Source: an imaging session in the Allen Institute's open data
# Cells that answer only a lone patch, in a visual cortex that discharges at rest

Show this mouse a small patch of moving dots on a dark screen, and about one in eight of the recorded excitatory cells responds selectively. Fill the rest of the screen with dots and those cells fall nearly silent, even when the background moves the opposite way and the patch ought to stand out. A few cells, commonest in primary visual cortex, do prefer that conflict. Meanwhile, in an area whose cells look well away from the patch, a separate group fires at the moment it disappears.

This cortex also has a peculiarity. Whenever the animal settles into quiet rest, brief, large discharges flare in all four recorded areas several times a minute. They resemble the epileptiform events known from some calcium-indicator mouse lines, and they stop when the mouse walks. Everything reported here comes from one session in one animal.

## The circuit and the experiment

An animal needs to know how the whole scene is moving, which usually reflects its own movement, and whether anything small is moving within it. Layer 2/3 of visual cortex is well placed to separate the two. Each excitatory cell is driven from a limited region of space, its receptive field, and is influenced from a much wider surround.

The mouse was a six-month-old male with the calcium indicator GCaMP6f in its excitatory neurons. It was head-fixed on a running disc and had no task. Four areas were imaged together about 9.5 times a second, each at two depths near 130 and 230 µm. They yielded 561 cell bodies: 143 in primary visual cortex (V1), 214 in the lateromedial area (LM), 153 in the rostrolateral area (RL) and 51 in the posteromedial area (PM).

After receptive field mapping, gratings and blank screens, the mouse saw 2,024 one-second displays of moving dots, half a second apart. The dots formed a central patch alone, a whole field with one direction, or a patch moving differently from its background. Either all of the dots or 60% of them shared a direction, apart from a few displays with no net motion. The mouse walked on 13% of trials, slowly, at a median of about 4 cm/s.

Most cells were not looking straight at the patch. Among the 249 with a mappable receptive field, the median distance from the patch centre was 21° in V1 and LM, 27° in PM and 42° in RL. The patch's angular size is not known, but the session probably shows mainly what cortex does at the edge of an object and beyond it.

Below, "activity" means firing estimated from the calcium signal, and fluorescence changes are percentages of resting brightness. Counts of selective cells use a threshold that about 1% would pass by chance.

## Background dots silence the patch cells, whichever way they move

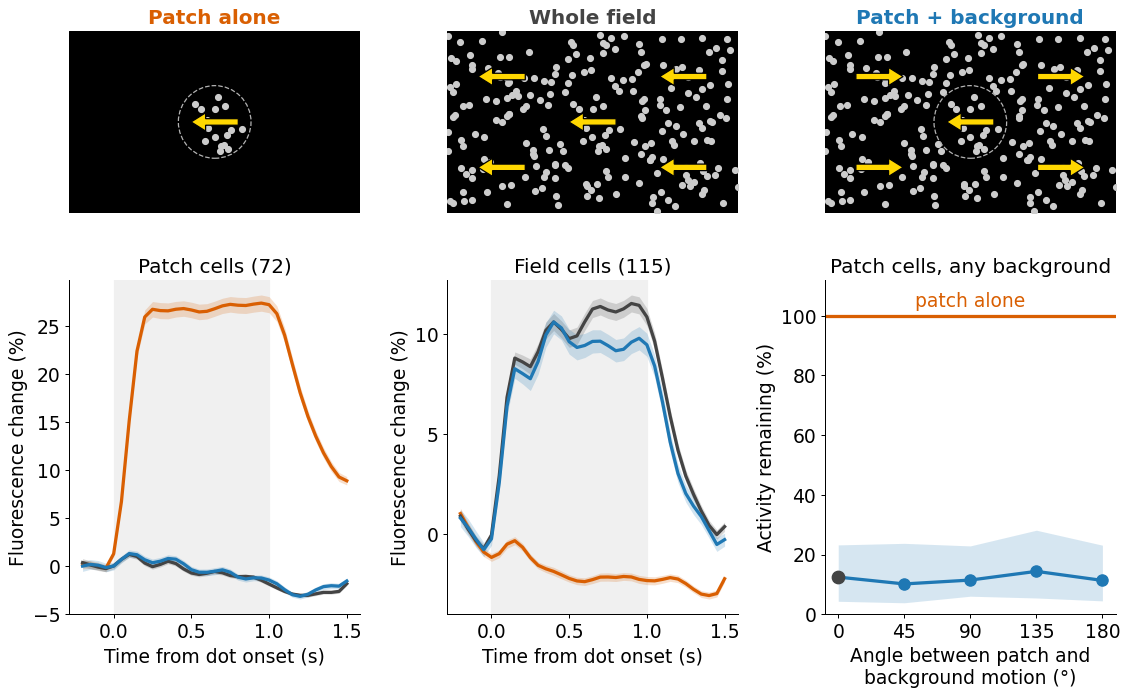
The top row sketches the three displays, not to scale, and the traces below use the same colours. Seventy-two cells (13%) were excited by the lone patch and preferred it to the whole field. These patch cells numbered 15 in V1, 36 in LM, 17 in RL and 4 in PM. The median one brightened by 13%, and a few far stronger cells lift the average trace to twice that. Another 115 cells (20%), the field cells, had the reverse preference. In V1 and LM, patch cells looked somewhat closer to the patch centre than field cells did, at a median of 15° against 21°.

The background removed nearly the whole response of patch cells. On trials not used to select it, the median patch cell kept 12% of its activity when the background moved with the patch and 11% when it moved the opposite way. Angles in between left 10–14% (right panel, with the middle half of cells shaded). Only 7 of the 72 were measurably released by opposing motion. Patch cells cared little about the patch's own motion either. Six were tuned to its direction, and dots with no net direction still evoked a median 82% of the usual activity.

The suppression was complete within the first 0.2 s, before the pupil had changed much. It held wherever the eye was pointing. It also held during walking, when the group kept 8% of its activity against 10% at rest. Locomotion is known to weaken surround suppression for gratings (Ayaz and colleagues, 2013), but this mouse's slow walking did not loosen it.

These cells behave as detectors of an isolated bright thing. A likely mechanism is inhibition pooled over a wide region and over all directions. Somatostatin interneurons are known to supply surround suppression in mouse layer 2/3 (Adesnik and colleagues, 2012), though none were recorded here. The background also adds a great deal of light, so some or all of the suppression may be inherited from the retina and thalamus.

## Some RL cells mark the disappearance of a distant patch

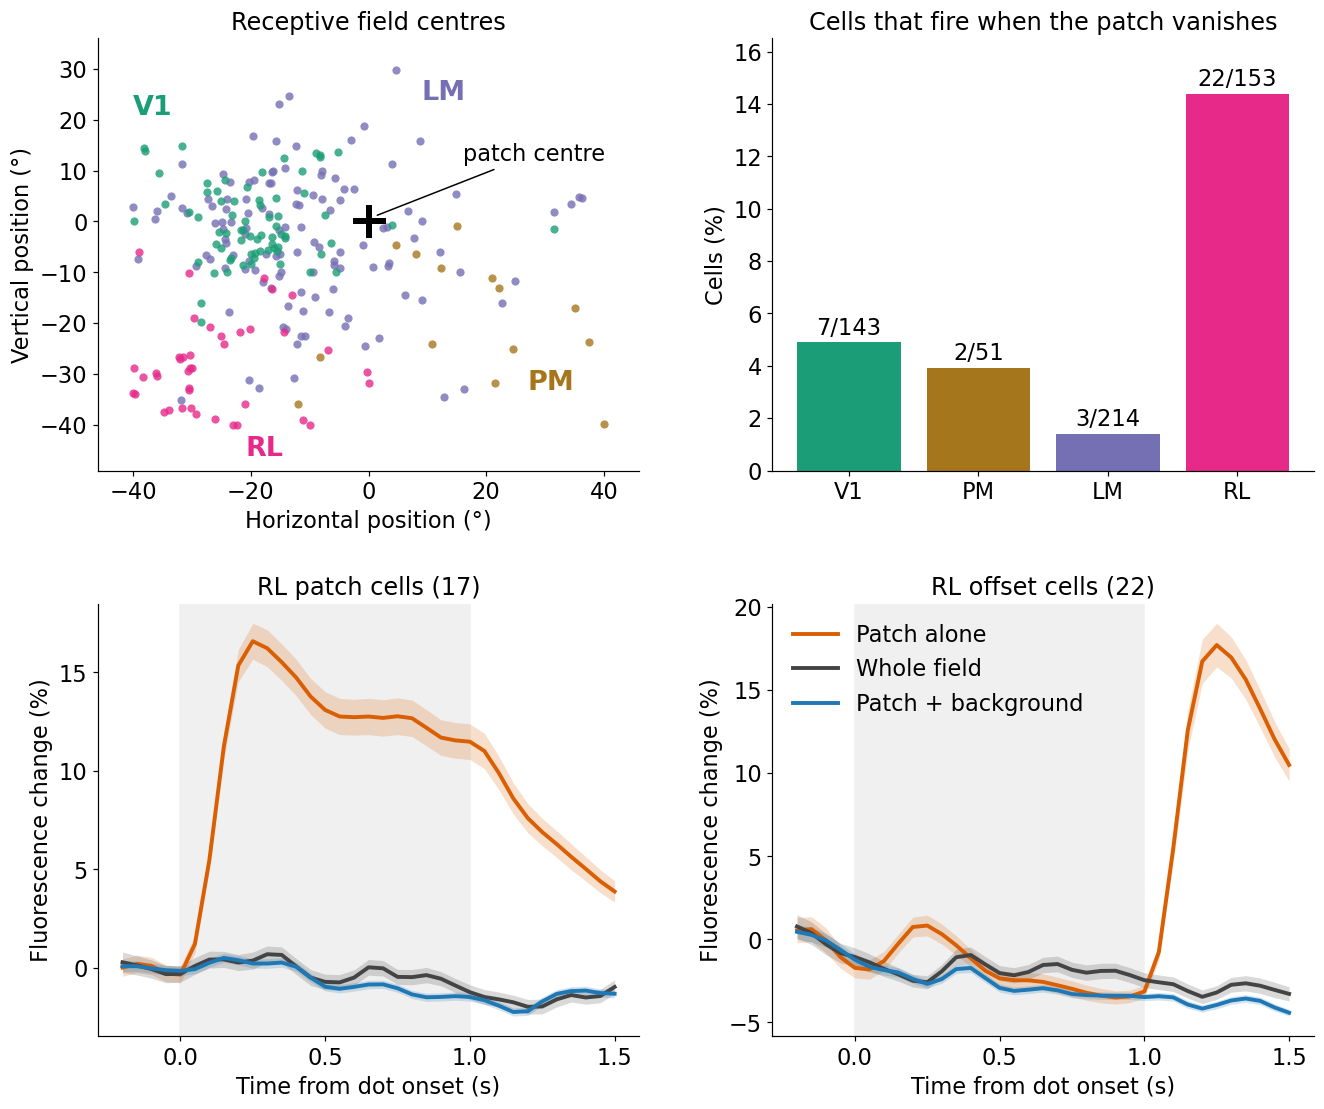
RL's mapped receptive fields lay in the lower corner of the tested region, farthest from the patch. Yet 22 of its 153 cells (14%) fired specifically when the lone patch vanished, compared with 12 of 408 cells (3%) in the other areas. Their fluorescence rose by 19% on average and 8% in the median cell, reaching half its peak about 0.11 s after the patch went off. When patch and background vanished together, it did not rise at all. The contrast held on trials not used to pick the cells.

Five especially strong cells made RL's summed activity 1.5 times as high just after the lone patch as during it, against 0.4 to 0.8 in the other areas. The median RL cell showed no such rise. Only one of the 22 offset cells was among the area's 17 patch cells, though chance would give just two or three. Seven offset cells had mappable receptive fields, a median of 42° from the patch centre.

The offset response was equally large at rest and during walking, and it exceeded the signal in the surrounding neuropil, the mesh of axons and dendrites between cell bodies. It was too abrupt to follow the slow widening of the pupil, although its size was weakly related to that widening (correlation 0.23).

One guess is that the patch inhibits these cells from afar and they rebound when it ends, whereas a full screen leaves suppression that outlasts the dots. A plainer possibility is that light scattered from the patch makes a faint, diffuse step in brightness, to which some RL cells are sensitive. That account must also explain why they ignore the far larger step at the end of a full screen. The session cannot decide between them, nor say whether any area looking this far from the patch would do the same.

## A few V1 cells need two motions in conflict

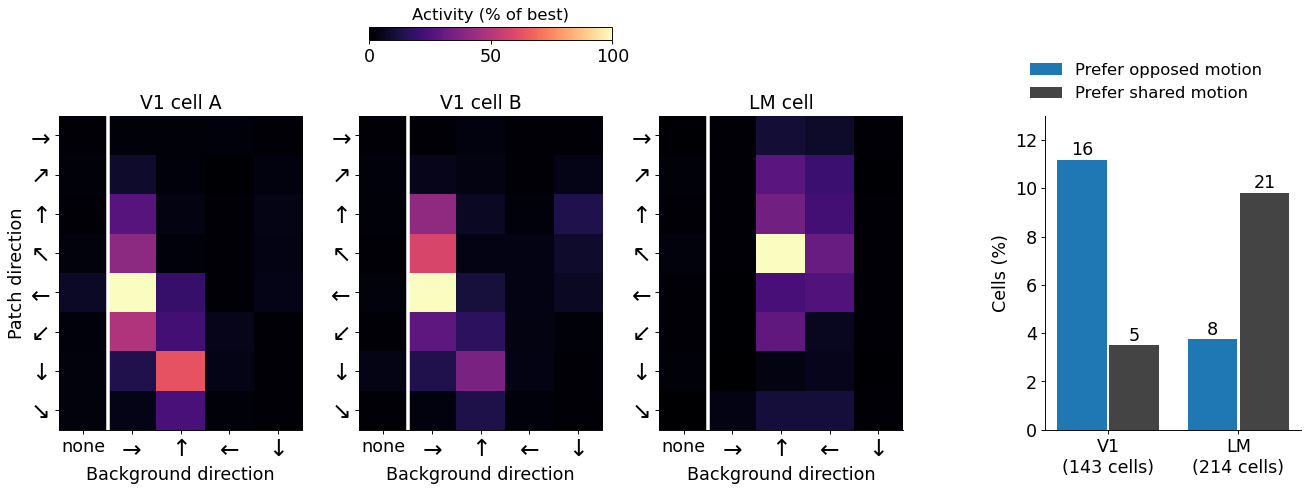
Each coloured map shows one cell's activity across combinations of patch and background direction, with the lone patch in the left column. Cells A and B, the two most striking cases, lay 139 µm apart in the upper V1 plane. A leftward patch on a rightward background raised their fluorescence by 127% and 255%. The same patch alone, either uniform field, or the two directions swapped raised it by 6% at most. Both also answered a downward patch on an upward background, more weakly. They were separate neurons, and were barely correlated during a grey screen.

Their responses built slowly, taking about 0.45 s to reach half height, and favoured clean motion. They appeared on about eight in ten of the best presentations when all dots followed their direction, but three in ten when only 60% did. The cells also responded more when the gaze had carried V1's receptive fields toward the patch (correlations 0.47 and 0.77). They seem to need the boundary in the right place.

Milder preferences were more common, and their balance differed between areas. In V1, 16 cells preferred opposed motion and 5 preferred motion shared to within 45°. In LM the counts were 8 and 21. Chance would give two or three of each kind in the entire recording, and about nine in ten of these preferences kept their sign on separate trials. The LM cell in the figure ignored the lone patch and responded best when patch and background both moved roughly up or up-left.

Summed activity in the upper V1 plane was 69% higher for opposite motion than for uniform motion, or 22% without cells A and B. Its median cell gained nothing, nor did the deeper plane. The contrast between V1 and LM thus rests on a selective minority, and across all cells the two areas did not differ reliably.

Excitatory cells at the surface of the mouse superior colliculus are known to be boosted by an opposing surround (Barchini and colleagues, 2018). Cells A and B go further, because the patch alone gives them almost no response to boost. A plausible mechanism is a high firing threshold applied to two neighbouring inputs that prefer different directions. The LM cells could apply the same rule to inputs that prefer similar directions.

## Direction is clearest in V1 and LM, and weakest in RL

The direction of whole-field motion mattered to 36% of V1 cells, 29% of LM cells, 16% of PM cells and only 5% of RL cells. These are lower bounds, since the more numerous patch-plus-background displays revealed tuning to the background in 62%, 57%, 45% and 24%. Cells tuned to the whole field were strongly selective. The opposite direction evoked 12% of their preferred activity, and dots with no net direction about 20%. With 60% of the dots moving the preferred way they gave 63%, so their output roughly followed the share of dots going their way.

On single trials, the population identified which of four directions the background took 92% of the time. Equal groups of 51 cells managed 59% in V1, 57% in LM, 50% in PM and 39% in RL. The population identified the direction of the embedded patch only 23% of the time, against 14% by chance, which fits cells that mostly look beside the patch.

PM had the faintest signals, but RL's weak showing was not just poor signal. Among cells with clear calcium transients, 4 of 101 were tuned in RL against 48 of 113 in V1. Other work ranks PM and RL above V1 and LM, though for how overall activity grows with motion coherence rather than for direction tuning (Sit and Goard, 2020).

In V1 and LM, 41% of deeper cells were tuned, against 20% of upper cells. Deeper cells also gave clearer signals, and at equal signal quality the gap narrowed to 37% against 24%. The remainder may reflect stronger drive nearer layer 4. Neighbours were hardly more alike in tuning than distant cells, with correlations of about 0.03 or less both at 20–50 µm and beyond 200 µm. Shared trial-to-trial fluctuations were weak and fell gently, from 0.03 between neighbours to 0.02 beyond 200 µm and 0.01 between areas. Differently tuned cells are thus intermingled, as is usual in mouse cortex.

## At rest, brief discharges reach all four areas

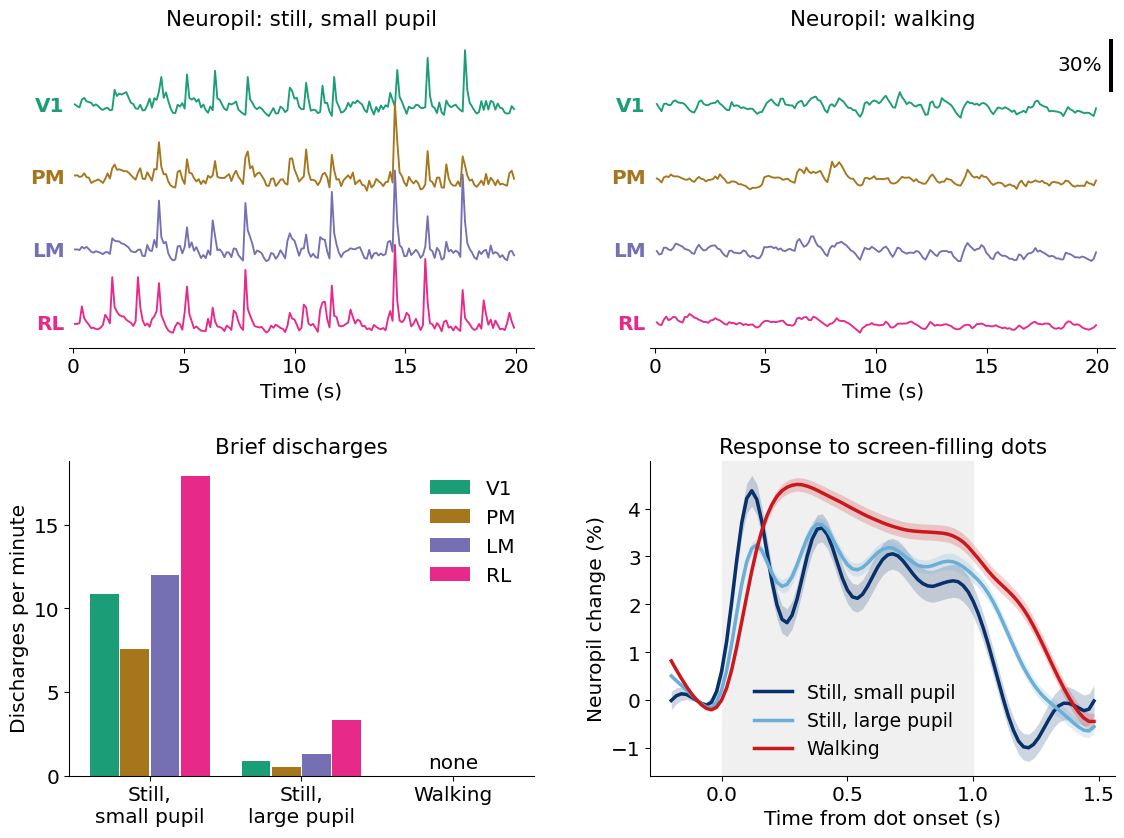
The upper traces show the neuropil of each area during 20 s of rest and 20 s of walking. At rest it repeatedly brightened within a single frame and fell back almost as fast. Discharges that exceeded 20% typically reached about 30%, and the largest doubled the fluorescence. The average response to a screen full of dots was only about 4%. A discharge lasted about 0.13 s at half height, which is as brief as this imaging can resolve.

RL had 678 such discharges in 69 minutes, LM 436, V1 382 and PM 235. They were often shared: 83% of those in V1 had a partner in LM within one frame, against 6% by chance. About a quarter of all discharges passed 20% in all four areas, and a third did so in RL alone.

Arousal governed them closely. While the mouse was still and its pupil small, each area produced 7 to 18 a minute. With the mouse still and its pupil large, the rate fell to between 0.5 and 3. None occurred in nearly seven minutes of walking. They continued on grey and black screens, so they need no moving stimulus, and their absence during walking argues against brain motion as the cause.

Brief, widespread epileptiform events have been described in mice carrying this indicator transgene, including one of five mice of this exact genotype (Steinmetz and colleagues, 2017). Those events were largest toward the front and side of the cortex and often missed visual areas. RL is the most forward area imaged here, so its high rate fits a source in that direction. Without an electrical recording, the identification remains probable at best, and unusually strong bursts of normal drowsy activity cannot be excluded.

The discharges do not explain the suppression of patch cells or the RL offset response. Both were undiminished on the 74% of trials that were free of them.

## Walking replaces a ringing response with a larger, smooth one

The resting cortex also answered the stimulus differently (lower right panel above). With the mouse still and its pupil small, a screen full of dots produced peaks at 0.12, 0.40 and 0.68 s, a rhythm of about 3.6 cycles per second. The neuropil rose by 4.4%, fell back to 1.6% and rose again to 3.6%. The timing was nearly the same in all four areas, and the rhythm remained on trials without large discharges.

The ringing weakened when the pupil was large and disappeared during walking. The walking response started more slowly and reached its single peak near 0.3 s, about when the resting response was in its trough. Since the displays were the same, the rhythm must arise in the animal. Visually evoked oscillations at 3–5 Hz are known in mouse V1 (Einstein and colleagues, 2017) and have been tied to the loop between thalamus and cortex (Nestvogel and McCormick, 2022). That loop is the probable source.

Walking multiplied the activity of the median field cell by 1.8, whereas a large pupil without walking gave only 1.1. Most walking came late in the session, but the gain was still 1.6 within the last quarter alone. Individual cells differed widely, with the middle 80% ranging from a halving to a 3.4-fold increase.

On discharge-free trials, walking raised activity in 127 cells and lowered it in 45. V1 was lopsided, with 40 up and 5 down, while RL was divided, with 27 up and 20 down. Including trials with discharges raised the suppressed count to 72, so some apparent suppression by walking is probably just the loss of discharges.

For all this change, the direction signal barely moved. The population identified background direction on 91% of resting, small-pupil trials and about 94% of walking trials. Over a full second, state altered the size and timing of the response much more than its message.

## The last display's extent matters, but not its direction

No adaptation to direction was measurable across the half-second gap. Among 121 strongly tuned cells, the response to the preferred direction was 1.05 times as large after the same direction as after the opposite one (95% interval 0.92 to 1.19).

The extent of the previous display did matter. The same cells gave 25% more to their preferred direction after a lone patch than after a full screen (interval 13% to 38%). The median patch cell, however, gave only 6% more to a patch that followed another patch, and averaged over all directions the median field cell was unchanged.

A lone patch leaves the screen mostly dark for two seconds between full displays, and the pupil was about 40% wider when the next trial began. Yet about four-fifths of the boost remained at equal pupil size. Recovery from adaptation is the likelier cause, whether in a retina rested by darkness or in a cortex freed from slow, untuned suppression.

## What the session suggests

In this mouse, layer 2/3 divides a moving scene among largely different groups of cells. One group answers a lone patch on a dark screen with little regard to its direction, and another reports the direction of the wide field. A small set, commonest in V1, reports particular conflicts between two motions. Some RL cells fire when the lone patch goes. The division is measured, while the inhibition and thresholds offered to explain it are inferred, and the patch's isolation cannot be separated from the darkness around it. Because this cortex may be mildly epileptiform, its proportions, and especially its resting dynamics, need confirming in other animals.

